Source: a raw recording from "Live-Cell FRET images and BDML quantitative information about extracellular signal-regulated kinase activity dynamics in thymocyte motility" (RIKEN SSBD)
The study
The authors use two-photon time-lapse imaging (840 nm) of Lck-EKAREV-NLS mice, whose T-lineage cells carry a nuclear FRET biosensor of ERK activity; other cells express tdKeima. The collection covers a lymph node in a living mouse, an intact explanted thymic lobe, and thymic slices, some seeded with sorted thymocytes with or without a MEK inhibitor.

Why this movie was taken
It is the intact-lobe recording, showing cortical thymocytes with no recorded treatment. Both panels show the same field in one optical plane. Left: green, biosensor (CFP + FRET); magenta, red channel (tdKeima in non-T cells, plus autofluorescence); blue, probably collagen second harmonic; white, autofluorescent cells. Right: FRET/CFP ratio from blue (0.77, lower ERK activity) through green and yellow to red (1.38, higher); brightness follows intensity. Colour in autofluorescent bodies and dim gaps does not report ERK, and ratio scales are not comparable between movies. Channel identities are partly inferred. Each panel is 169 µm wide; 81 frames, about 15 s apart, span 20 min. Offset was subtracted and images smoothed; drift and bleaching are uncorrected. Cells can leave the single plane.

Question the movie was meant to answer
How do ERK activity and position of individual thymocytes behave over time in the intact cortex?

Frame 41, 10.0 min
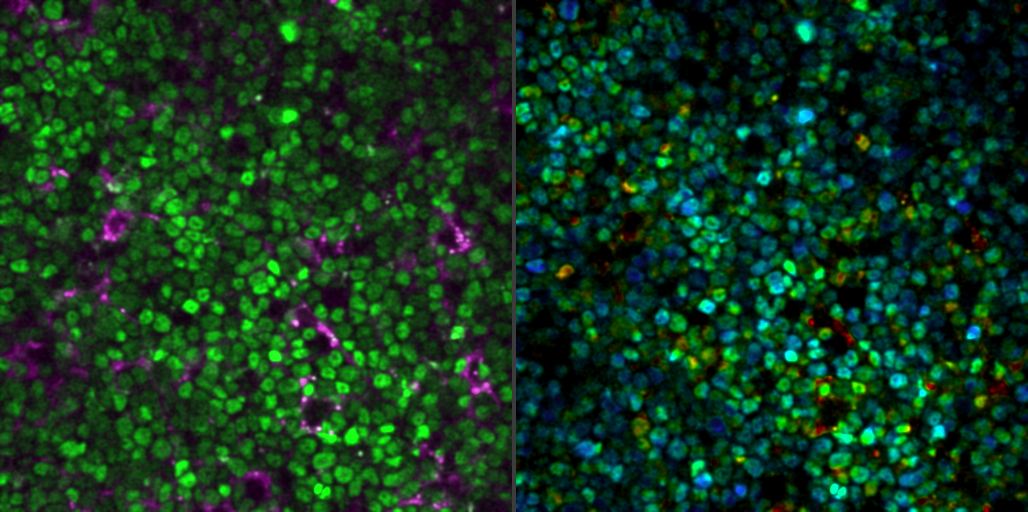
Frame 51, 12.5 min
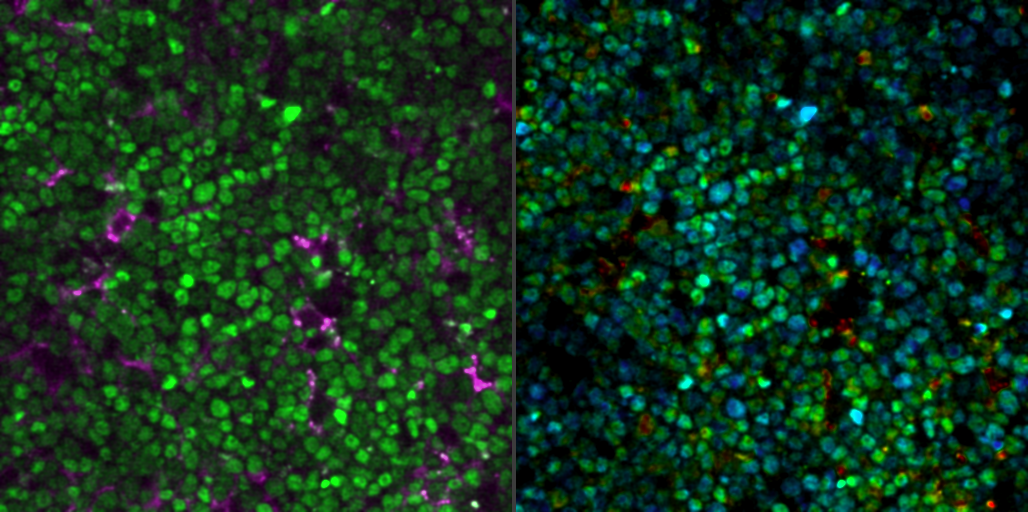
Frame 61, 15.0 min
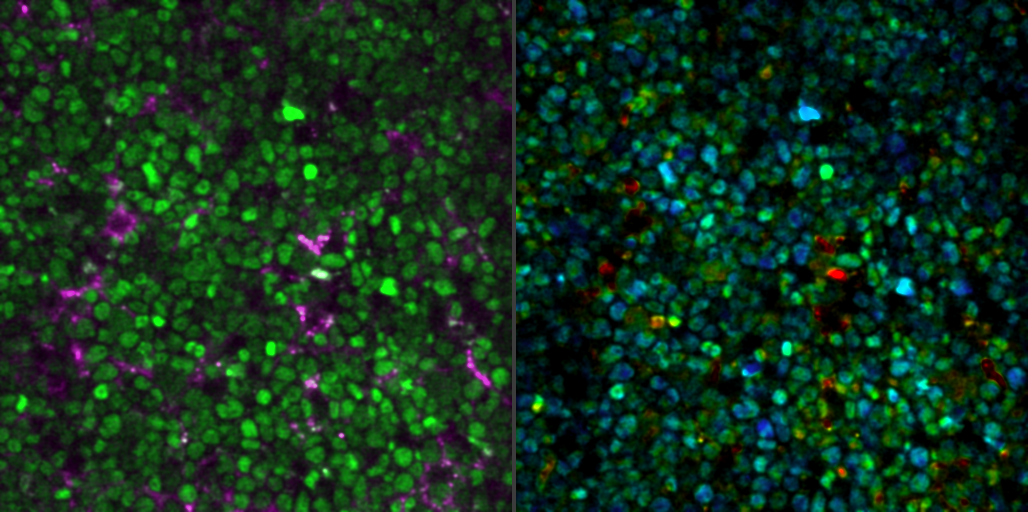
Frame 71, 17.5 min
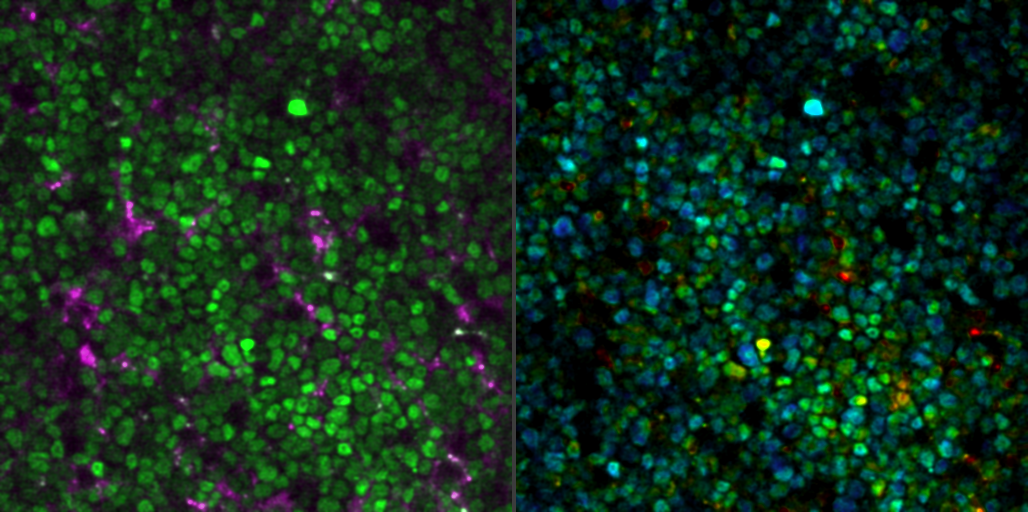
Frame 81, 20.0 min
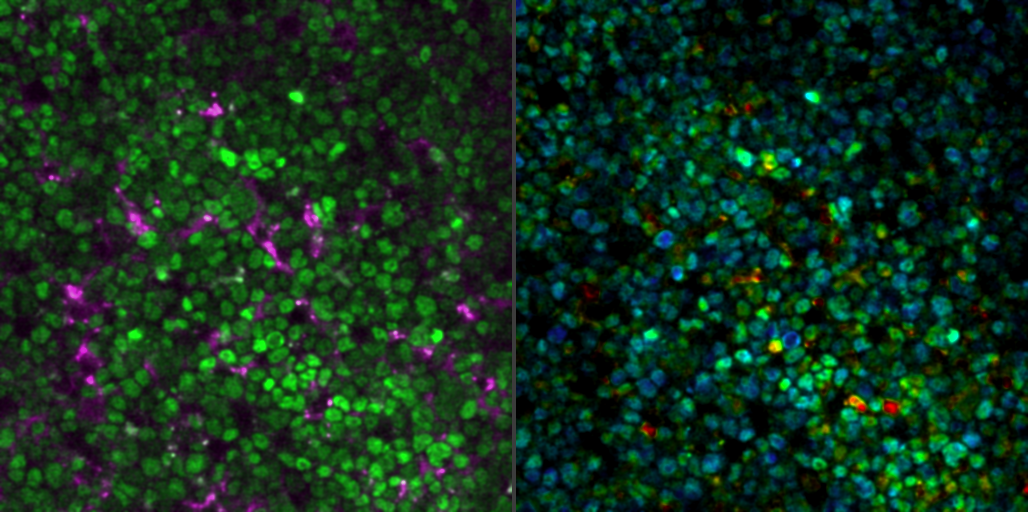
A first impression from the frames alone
Stepwise ERK rise to a plateau in a stationary thymocyte. Notes: the ratio goes from about 1.06 to 1.36 within about 45 s, then holds near 1.30 to the end, with little displacement and steady biosensor signal. Entry into the plane explains this poorly. Inference: a switch-like response to a TCR encounter. The movie ends before any shut-off, so pulse length is unknown.

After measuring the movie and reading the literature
One cell's ERK sensor jumps, then stays high
In the last 90 seconds of a film of an explanted mouse thymus, the ERK sensor signal of one nearly motionless immature T cell (one of 463 nuclei followed) went from near average to among the highest readings within 45 seconds and stayed high until filming ended, but the trigger cannot be seen and a swap with a touching nucleus is not excluded.

Thymocytes need ERK signalling to be selected, and this film asks how cortical cells' ERK activity changes over time. The first reader pointed to a nucleus that seemed to switch on near the end. The deciding tests (raw CFP and FRET, a z-stack, a MEK inhibitor) cannot be run here, so what follows is a ratio change in display images of one plane.

The change is there, in 1 nucleus of 463 tracked. The ratio was 1.04-1.06 at frames 74-75, 1.22 at frames 76-77, at least 1.35 at frame 78, then 1.31-1.29 to the end. The population median is 0.98 and the 99th percentile of bright, low-red nuclei 1.23. The whole nucleus shifts, with brightness at 194-215 and less than 2 µm of movement. The ring and the nuclei above and below do not rise. Red in the nucleus barely changes, and red at its left flank rises only after the ratio. Reconstructed CFP falls as FRET rises, but these are not independent channels.

The main doubt is identity. The nucleus came into view only at frames 73-75. The shape match at both steps is 0.81, typical of one nucleus (median 0.82) but also at the upper tail of different nuclei (95th percentile 0.82). A dimmer nucleus sliding in could not produce the change; a second, equally bright and similar one could. Across the movie, large upward jumps match shape about as well as small changes (61% against 68% at 0.80 or more), which gives swaps no clear support but is weak evidence.

Five of 463 nuclei, this one included, pass the same test for a rise. Of the other four, two rise and fall over about 2-3 minutes, with area changes or close neighbours, and two are confounded. Other censuses found more falls than rises, so I claim no excess of rises.

The interpretation goes too far. 'Switch-like' rests on two steps sampled every 15 s, and the plateau is 45 s. Nothing reports the TCR or antigen, and no new red contact marks the onset. Integrin signalling, which the authors also propose, fits equally well.

The source paper says of this video that spontaneous pulses were 'rarely observed'. Calcium studies already show brief or abrupt signals in thymocytes. My conclusion: probably (about 60%) a rapid ERK activation of unknown cause, a new case of a known kind.

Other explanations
1. Replacement by, or overlap with, a touching high-ratio nucleus moving in z (about 30%). For: nucleus enters the plane at f73-75; the first step coincides with a ~1 µm shift; shape match 0.81 is not discriminating; mimics occur, for example f15-17 near (416,412) and (178,312). Against: steady brightness; outline retained by eye; a mixing estimate allows only ~20% of the f75 light from a ratio-1.28 nucleus, so a second equally bright, similar nucleus is needed. Movie-wide test: shape match >=0.80 in 61% of up-jumps beyond 0.12 (n=23) and 68% of small changes (n=2099): no clear excess of swaps among jumps, but weak evidence.
2. Autofluorescence or tdKeima bleed-through (about 3%). Against: red-rich high-ratio bodies have median red 106, green 38; ~13 extra FRET units should raise red clearly, it rose ~2-5; left-flank red was flat at 39-41 through the rise. The left edge is contaminated at f80-81.
3. Mitosis or a dying nucleus altering the sensor (about 5%). For: small, bright, bilobed, beside a magenta-edged dark space. Against: lobes neither separate nor disperse, indented nuclei are common; area 95-152 px against quartiles 102-189. No death or cycle marker.
4. Drift, focus, bleaching, frame artefact (about 2%). Against: neighbours, median and sharpness flat.
5. Display processing: 1 µm smoothing and the fixed colour scale could mix neighbours and flatten the top, so the 1.38 ceiling may hide a higher peak; they cannot create a whole-nucleus change while the ring stays at 1.0. Single-plane excerpting could, through rival 1.

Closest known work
Nearest: PMC6277225 (opened): same movie, sensor and tissue; says spontaneous pulses were rare and high-ERK thymocytes move little. Left as new: only the onset numbers for one cortical cell, if the event is real.
PMC8116051 (opened, passages): serial transient calcium signals in positively selecting thymocytes in cortex of slices, about one per 75 min (OT-1) or 2 h (TG6), with a pause in OT-1. Same: short signals, pausing. Differs: calcium, TCR transgenics, known ligand.
PMC3660248 (opened, passages): added peptide makes individual thymocytes convert rapidly from non-signalling to signalling (calcium) with arrest. Same: abrupt single-cell onset. Differs: calcium, imposed negative-selection ligand.
PMC10257726 (abstract only): pulsatile EKAREV-NLS signals in embryonic stem cells.

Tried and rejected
A strict census gave more falls than rises (5 up, 11 down at >0.08; at >0.15, 0 up and 1 down). It goes against an excess of rises, but it missed the target because it split the two lobes, so it was not used as a null. An earlier loose tracking also gave more falls (146 up, 177 down beyond 0.15), with poor identity and red bodies included. The lobe-merging census recovered the target (5 up, 1 down), and single-frame jumps were 23 up, 7 down; the asymmetry thus depends on segmentation and I claim none. The bright nucleus at the same place in f67-71 (ratio 1.03-1.12) was considered as baseline, but the link through f72-74 is too weak. Onset-locked red contact was tested: not found. Raw reciprocity could not be tested.

